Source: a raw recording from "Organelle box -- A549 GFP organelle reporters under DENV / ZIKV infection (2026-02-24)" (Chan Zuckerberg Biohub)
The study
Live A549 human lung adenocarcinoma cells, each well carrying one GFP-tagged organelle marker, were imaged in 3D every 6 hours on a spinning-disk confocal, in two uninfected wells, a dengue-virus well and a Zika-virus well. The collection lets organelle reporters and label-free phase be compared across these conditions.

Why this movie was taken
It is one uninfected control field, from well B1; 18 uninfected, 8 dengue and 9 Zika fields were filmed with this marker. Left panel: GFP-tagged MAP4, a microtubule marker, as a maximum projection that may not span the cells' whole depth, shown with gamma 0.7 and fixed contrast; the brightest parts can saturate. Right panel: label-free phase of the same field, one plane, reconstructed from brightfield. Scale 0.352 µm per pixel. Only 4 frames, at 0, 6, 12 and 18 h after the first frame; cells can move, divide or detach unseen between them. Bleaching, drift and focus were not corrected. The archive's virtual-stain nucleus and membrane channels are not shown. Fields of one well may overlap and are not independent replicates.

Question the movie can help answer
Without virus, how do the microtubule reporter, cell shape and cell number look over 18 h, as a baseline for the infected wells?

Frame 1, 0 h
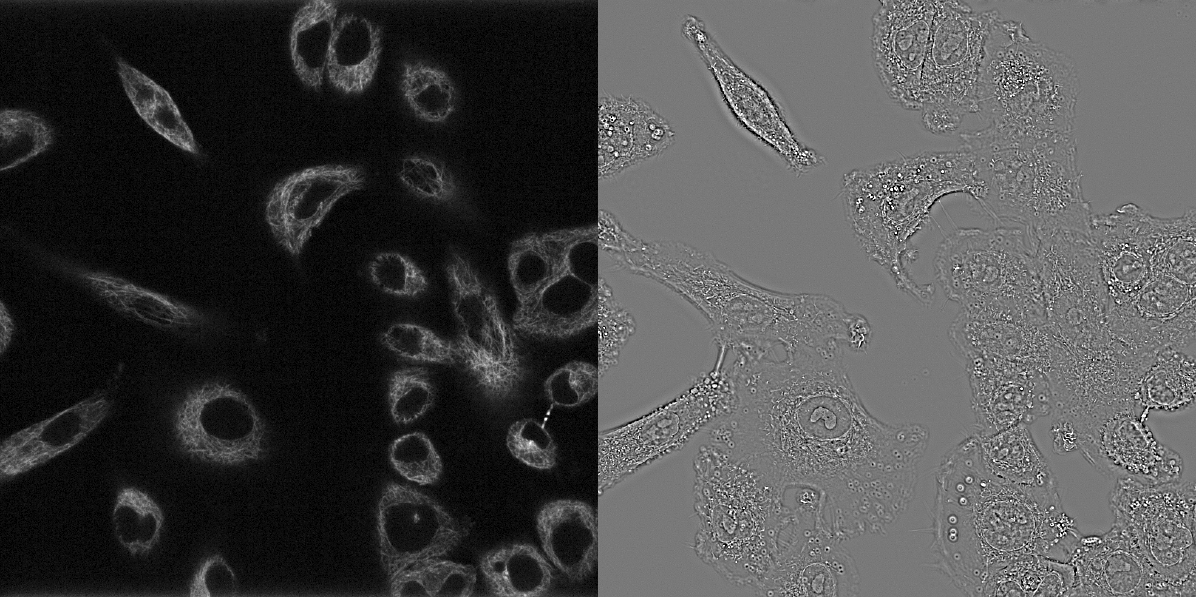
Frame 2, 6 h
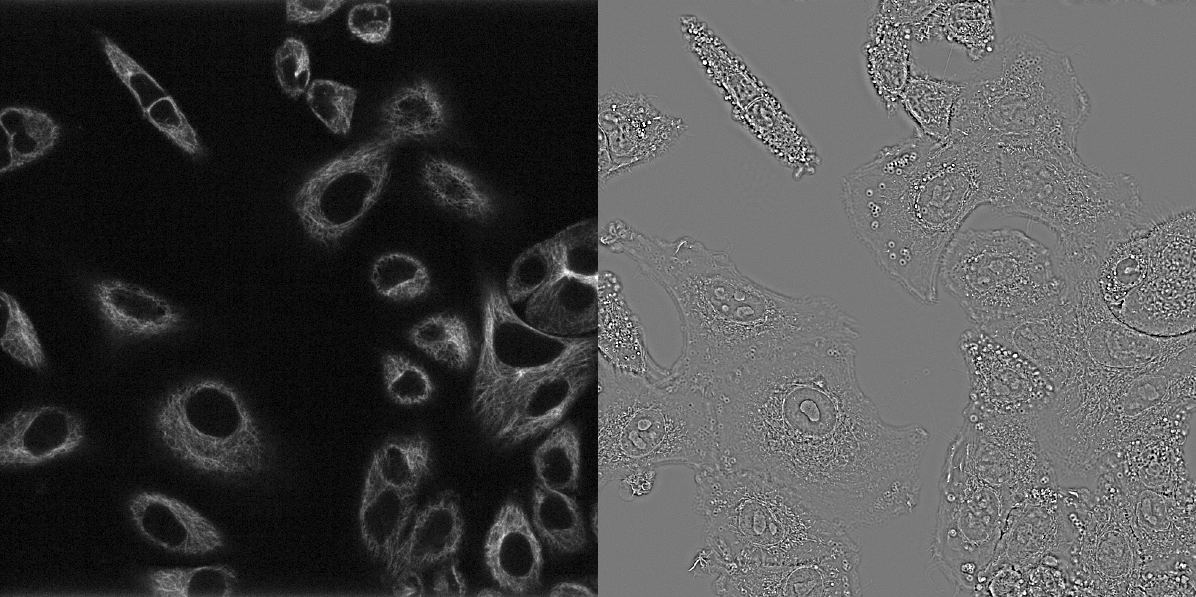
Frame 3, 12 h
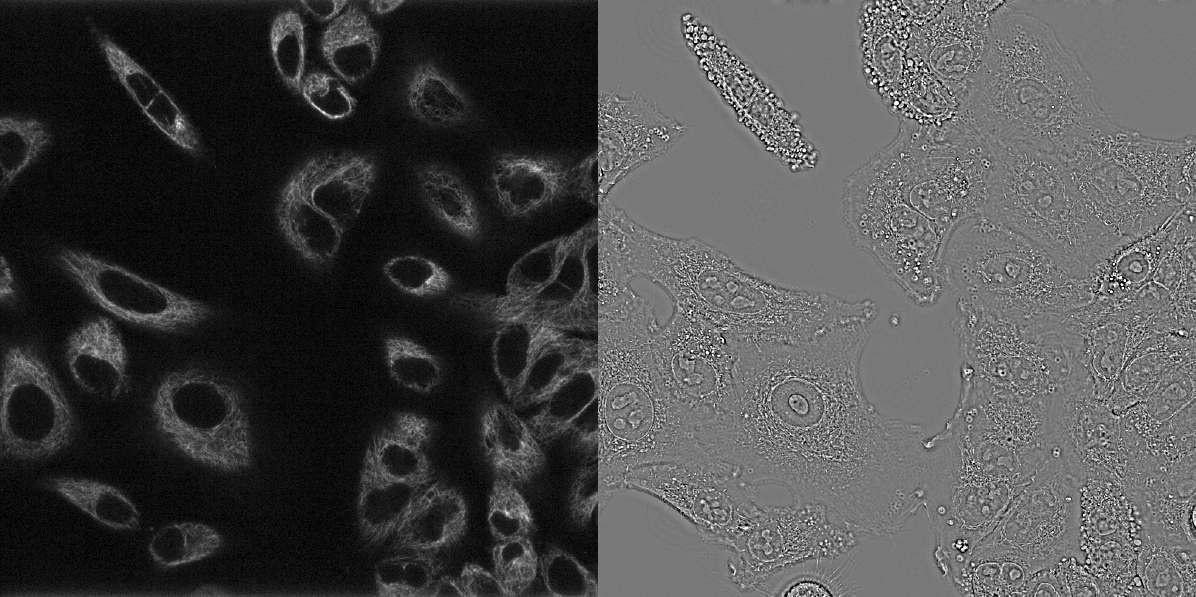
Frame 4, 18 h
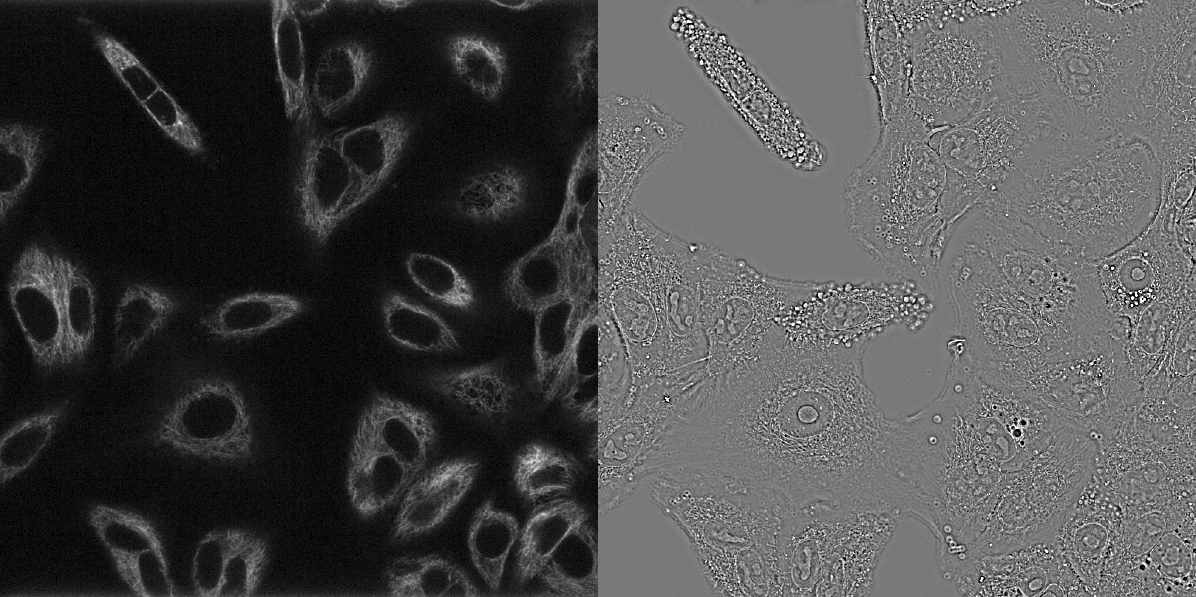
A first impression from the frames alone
Smooth spindle cell becomes blebbed and partitioned by 6 h, then keeps its place, orientation and microtubules for 12 h. Seen: phase blebs cover the surface from 6 to 18 h, while MAP4 keeps a smooth filamentous outline with a thin septum between two nuclei. Compact beaded cells in the patches flatten, but this unit does not. Established: apoptotic blebbing usually ends in fragmentation within hours, and post-mitotic blebbing is usually short. Inference: this may be a stable blebbing state, with high cortical contractility and poor adhesion, perhaps after a division whose daughters never respread. Loss of neighbour contact may contribute.

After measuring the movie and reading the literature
A lone two-nucleus cancer cell looks bubbly
One isolated spindle-shaped lung cancer unit, which probably already held two nuclei at the start, is covered in small surface bubbles in the three pictures taken at 6, 12 and 18 hours, while its microtubules stay filamentous; bubbly cells were also seen in all five other fields checked.

No test of viability, contractility, adhesion or minute-scale bleb motion can be run on this movie. What follows rests on one unit in four snapshots.

The lone spindle at upper left has smooth sides at 0 h and is bead-covered at 6, 12 and 18 h. Bead detections rise from 44 to 103, 117 and 123; those beyond the MAP4 outline from 8 to 36, 37 and 42. The other two thirds may partly be vesicles or nuclear texture. Orientation stays within 39.7-42.0 degrees and the centroid moves about 3.8 µm.

The first reading needs three changes. Two MAP4 voids with a bright zone between them already exist at 0 h. The tips were beaded then. The unit is not static: phase area grows 25-31% depending on the mask. The septum is two nuclear rims with a thin MAP4 layer. One binucleate cell or two pressed sisters is nearly even, 55 to 45.

Projection cannot make the beads, which are in single-plane phase. It could have exaggerated the deeper voids and the sharp septum after 0 h, because the MAP4 projection may not span a tall cell. I saw neighbours in focus throughout but did not measure focus. Six-hour sampling could make repeated episodes look like one state; bead matching could not tell, as its control was weak.

Death is less likely: MAP4 remains filamentous and its signal is 534, 504, 492, 562. It is not excluded. Non-apoptotic blebbing of a poorly spread unit is my reading, about 75%; the cause is untested.

Beaded cells were seen by eye in 5 of 5 other movies, inside and outside patches, infected and uninfected; I did not count cells. In 1 of 5 (A1_5) an isolated two-nucleus unit is beaded at 0, 6 and 12 h. A smooth metaphase cell lies against it at 12 h, but two interphase nuclei remain, so this does not show that a beaded cell divided. An edge group in A1_0 is clearly beaded only at 18 h. The smooth-to-beaded spindle itself repeated in 0 of 5. Isolation as a cause is therefore untested.

The record has no paper. The nearest opened paper, PMC10778383, reports 0-5% spontaneous blebbing in HT1080 cells and uneven blebbing of daughters. What remains is one A549 example over 12 h. For the baseline, beads on cells in the four uninfected fields seen (main plus three) mean that beading alone should not be scored as virus damage.

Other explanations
Early or stalled cell death (about 10%): blebs fit; against it are filamentous microtubules, textured nuclei, retained signal and area growth to 18 h. No viability dye, so not excluded.
Intracellular vesicles or attached debris for most beads (about 10%): about two thirds of detections overlie the MAP4 area; against it, 36-42 lie outside it and round protrusions stand on the edge.
Other or mixed (about 5%).
Separate questions within blebbing: continuous against repeated episodes is untested at 6 h sampling. Division between 0 and 6 h is unlikely, as two voids are present at 0 h, but phase does not show two nuclei clearly then. Isolation as cause is untested: 2 isolated units with persistent beads were found, isolated cells were not scored, and beaded cells also occur inside patches. The claim that beaded patch cells flatten was not tracked.

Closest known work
Nearest: PMC10778383 (opened, passages). HT1080 cells on glass include 0-5% spontaneously blebbing cells, and daughter cells bleb at their poles, one sister longer than the other. Same: spontaneous non-apoptotic blebbing in a subset, uneven stopping after division. Differs: fibrosarcoma, vimentin marker, minute-scale timing. Left as new: only that an isolated two-nucleus A549 unit is beaded at three times spanning 12 h.
PMC4807848 (opened, passages): rapidly rounded CHO cells store excess surface in bleb-like protrusions. Differs: acute chemical detachment.
PMC7614879 (opened, passages): contractility and adhesion alter post-mitotic respreading. Differs: no long-term blebbing in the passages read.
PMC5454083 (abstract only): hormone-induced blebbing lasting at least 90 min.
PMC13286362 and PMC10753850 (abstract or opening only): low-adhesion contractile blebbing in cancer cells; blebs in cancer signalling.

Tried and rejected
Tile matching and whole-unit correlation to separate bead persistence from turnover: real overlapped null, and the positive control was weak. First tight segmentation failed at 18 h (52 µm²) and was replaced. Whole-field GFP registration was unreliable (a false 250-300 px shift in one step); phase registration was used but had high residual error. Field-wide bead counts (main 657 to 871; others 755 to 1877) include other granular texture and do not rank fields. A possible second edge case in A1_0 is clearly beaded only at 18 h, so it does not support long persistence.

